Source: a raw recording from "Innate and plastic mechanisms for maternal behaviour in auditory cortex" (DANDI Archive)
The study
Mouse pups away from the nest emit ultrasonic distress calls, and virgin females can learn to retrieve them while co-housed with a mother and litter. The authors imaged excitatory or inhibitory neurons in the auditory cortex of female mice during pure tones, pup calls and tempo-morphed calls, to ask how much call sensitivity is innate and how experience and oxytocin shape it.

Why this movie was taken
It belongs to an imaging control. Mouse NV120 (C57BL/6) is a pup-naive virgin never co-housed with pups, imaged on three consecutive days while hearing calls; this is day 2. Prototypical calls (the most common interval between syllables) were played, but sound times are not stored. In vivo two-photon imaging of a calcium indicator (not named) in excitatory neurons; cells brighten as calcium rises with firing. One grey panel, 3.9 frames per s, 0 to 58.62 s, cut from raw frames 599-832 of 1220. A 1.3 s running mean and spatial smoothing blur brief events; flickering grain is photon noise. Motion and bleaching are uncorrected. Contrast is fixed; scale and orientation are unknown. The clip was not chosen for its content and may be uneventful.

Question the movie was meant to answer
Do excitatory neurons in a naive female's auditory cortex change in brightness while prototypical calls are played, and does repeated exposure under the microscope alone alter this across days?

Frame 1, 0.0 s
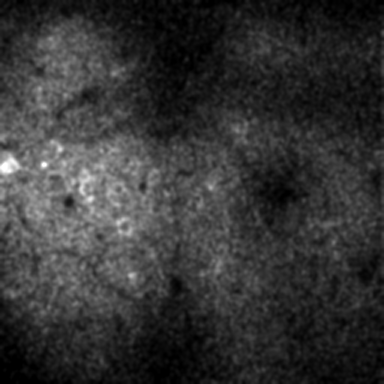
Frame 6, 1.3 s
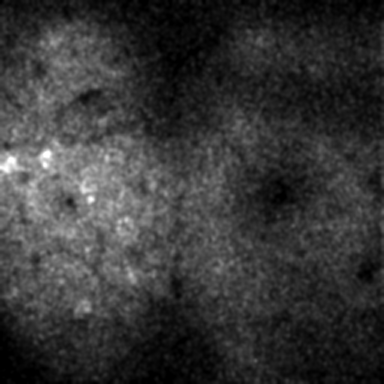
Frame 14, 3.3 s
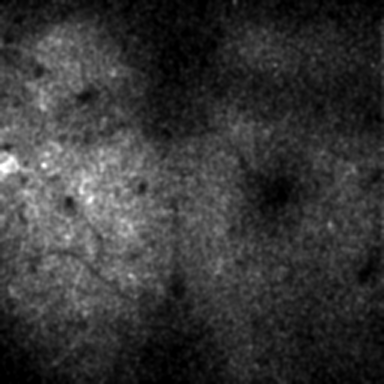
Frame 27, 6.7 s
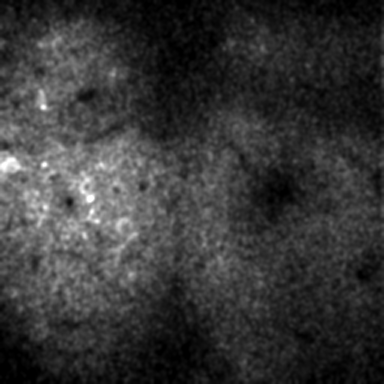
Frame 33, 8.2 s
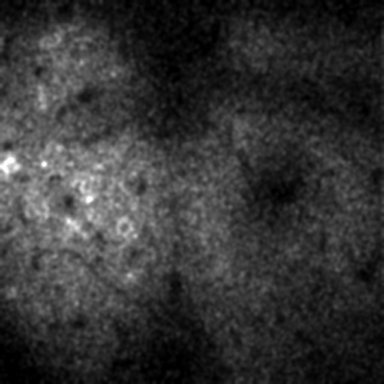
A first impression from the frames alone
One neuron's calcium transients fall close to a 10 s grid, with strongly varying size. The frames show peaks near 1.3, 11.3, 21.8, 42.0 and 52.2 s, with a near-noise rise near 31.6 s in the one empty slot. By arithmetic on these times, the spacing is about 10.2 s and each peak lies within a few tenths of a second of it. Size varies widely: about 1.7, 1.4, 1.9, 1.15, 1.4 and 1.8 times rest. Inference: a repeating input, possibly the calls, arrives on schedule while the cell's response varies, in a female with no pup experience. An internal slow rhythm or chance over six slots remains possible. The 31.6 s slot should not be counted as a detection without further evidence.

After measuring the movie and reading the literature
A neuron brightens on a probable 10-second playback clock
In a mouse that had never met pups, one hearing-area neuron brightened in six of six slots spaced about 10.2 seconds apart, by very different amounts, and because a few cells in two of four other call recordings keep the same clock counted from the start of the scan, the beat is most likely the sound playback schedule, although no sound log was available to prove it.

Not run, because the data were not available: alignment to a sound log, a silent recording, days 1 and 3, and the other frames of this file. That sound causes the flashes is therefore inferred.

The observation holds. The cell above the compact spot brightens in six of six slots about 10.2 s apart, five strongly and one weakly; the weak one at 31.6 s still exceeds every off-grid window and 150 of 150 control regions. The best fold period is 40 raw frames, and the cell passes a test that corrects for choosing it among 18 active sites (p = 0.0005). Averaging did not create this: smoothed noise and random-time transients never came near its score. But the three largest peaks alone, with a free period, are not significant (p = 0.47), and those same peaks are clipped by the fixed display, so only strong versus weak can be trusted.

The clock is not kept by most of the tissue. By the corrected test it appears in 2 of 18 sites here, 1 of 79 in EV27, 3 of 47 in NV63 (perhaps two cells), 0 of 98 in NV37 and 0 of 111 in EV52. Counts of all events show no significant excess on the grid in any movie, including this one and the tone movie. NV37, the only other prototypical-call movie, does not repeat it. What favours playback is that all six locked sites, in three mice, share the same phase, 4-6 frames after multiples of 40 counted from the start of the file. An animal's own rhythm has no reason to know when the scan began. Record lengths such as 1220 = 30x40+20 and a session name with three calls fit trials of 40 frames (inference). I put playback at about 0.85.

A scheduled movement or arousal change is the main remaining rival. The whole field, dark areas included, rises in the slots; the cell's trace correlates with it (0.51), and removing field, motion and focus lowers its fold score to 4.5, although motion and focus have no such period themselves.

Why size varies is untested. About three calls are probably interleaved, so call preference, trial variability and brain state are all open. Variable recruitment by repeated sounds is established in auditory cortex (PMC12685297), and the study's abstract already says naive virgins are neuronally sensitised to prototypical calls; its full text could not be opened. For one cell in one naive mouse, this is an expected kind of response, useful mainly as a clue to stimulus times.

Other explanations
1. Internal slow rhythm, about 5%. For: field also fluctuates between slots, often 3-4 s apart; most sites do not lock. Against: same scan-frame phase in 3 mice.
2. Chance plus selection of a striking cell, about 3%. For: p = 0.47 for three peaks, weak census. Against: family-wise p = 0.0005 among 18 sites; six random-time transients of the same sizes never reached F 12.3 in 4000 simulations (maximum 5.6).
3. Movement, arousal or focus change on the same schedule, about 7% as sole cause. For: the field and dark areas rise together; image similarity dips at phase 4-6 (0.723 against about 0.745, SD 0.014); the cell correlates with field 0.51, vertical shift 0.30, focus -0.29; regressing these out cuts F from 12.3 on a neuropil-divided trace to 4.5 on the raw residual. Against: shifts and focus have no 40-frame fold of their own (F 1.3, 0.7, 1.0); neighbouring spot and edge cell nearly flat. The regression also removes any real shared response. Movement evoked by the call itself remains open.
4. Scanner or file artefact every 40 frames: very unlikely, cell-shaped and absent from most sites.
5. For size: call identity, trial variability, state; not separable with about two repeats per call.

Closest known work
Nearest opened: PMC12685297 (passages), repeated identical sounds recruit different auditory cortex ensembles with high trial-by-trial variability under two-photon imaging. Same phenomenon; tones and holography, not pup calls in naive females. What is left as new: only one worked example in a naive female plus a recovered probable playback clock, which is a technical aid.
Source paper (abstract only): same data and already claims naive responses to prototypical calls.
PMC5830453 (passages): pup calls tag more auditory cortex cells in naive females as well as mothers; reliability said to rise in mothers. No single-trial calcium trace seen.
PMC8387235 (passages): same laboratory, playback, photometry or units.
PMC13321355 (passages): states time-locked left A1 call responses in mothers and experienced, not naive, virgins; a nominal contrast with this cell.
PMC4409554 (id from memory): not available.

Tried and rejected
- Processing: the 5-frame running mean blurs events to at least 1.3 s and limits onset precision. Noise averaged the same way never made F above 3.5, and random-time transients never above 5.6 (4000 each), so averaging did not create the period. The fixed display ceiling did flatten three peaks. The excerpt gives six slots of a probable 30; selection of this cell by a reader is covered by the family-wise test.
- Three-peak timing test: not significant.
- Event census: not significant in any of six movies.
- Whole-field and block folds in other movies: inconclusive except EV27; block fold did not pick 40 in the main movie either, so it is insensitive.
- Phase-randomised surrogate for the main field: p = 0.02; chunk shuffle 0.0005.
- Earlier NV63 and EV27 p values were for chosen cells; replaced by a check.
- The fixed-window probability 7.6e-5 is withdrawn: the window was set after looking.

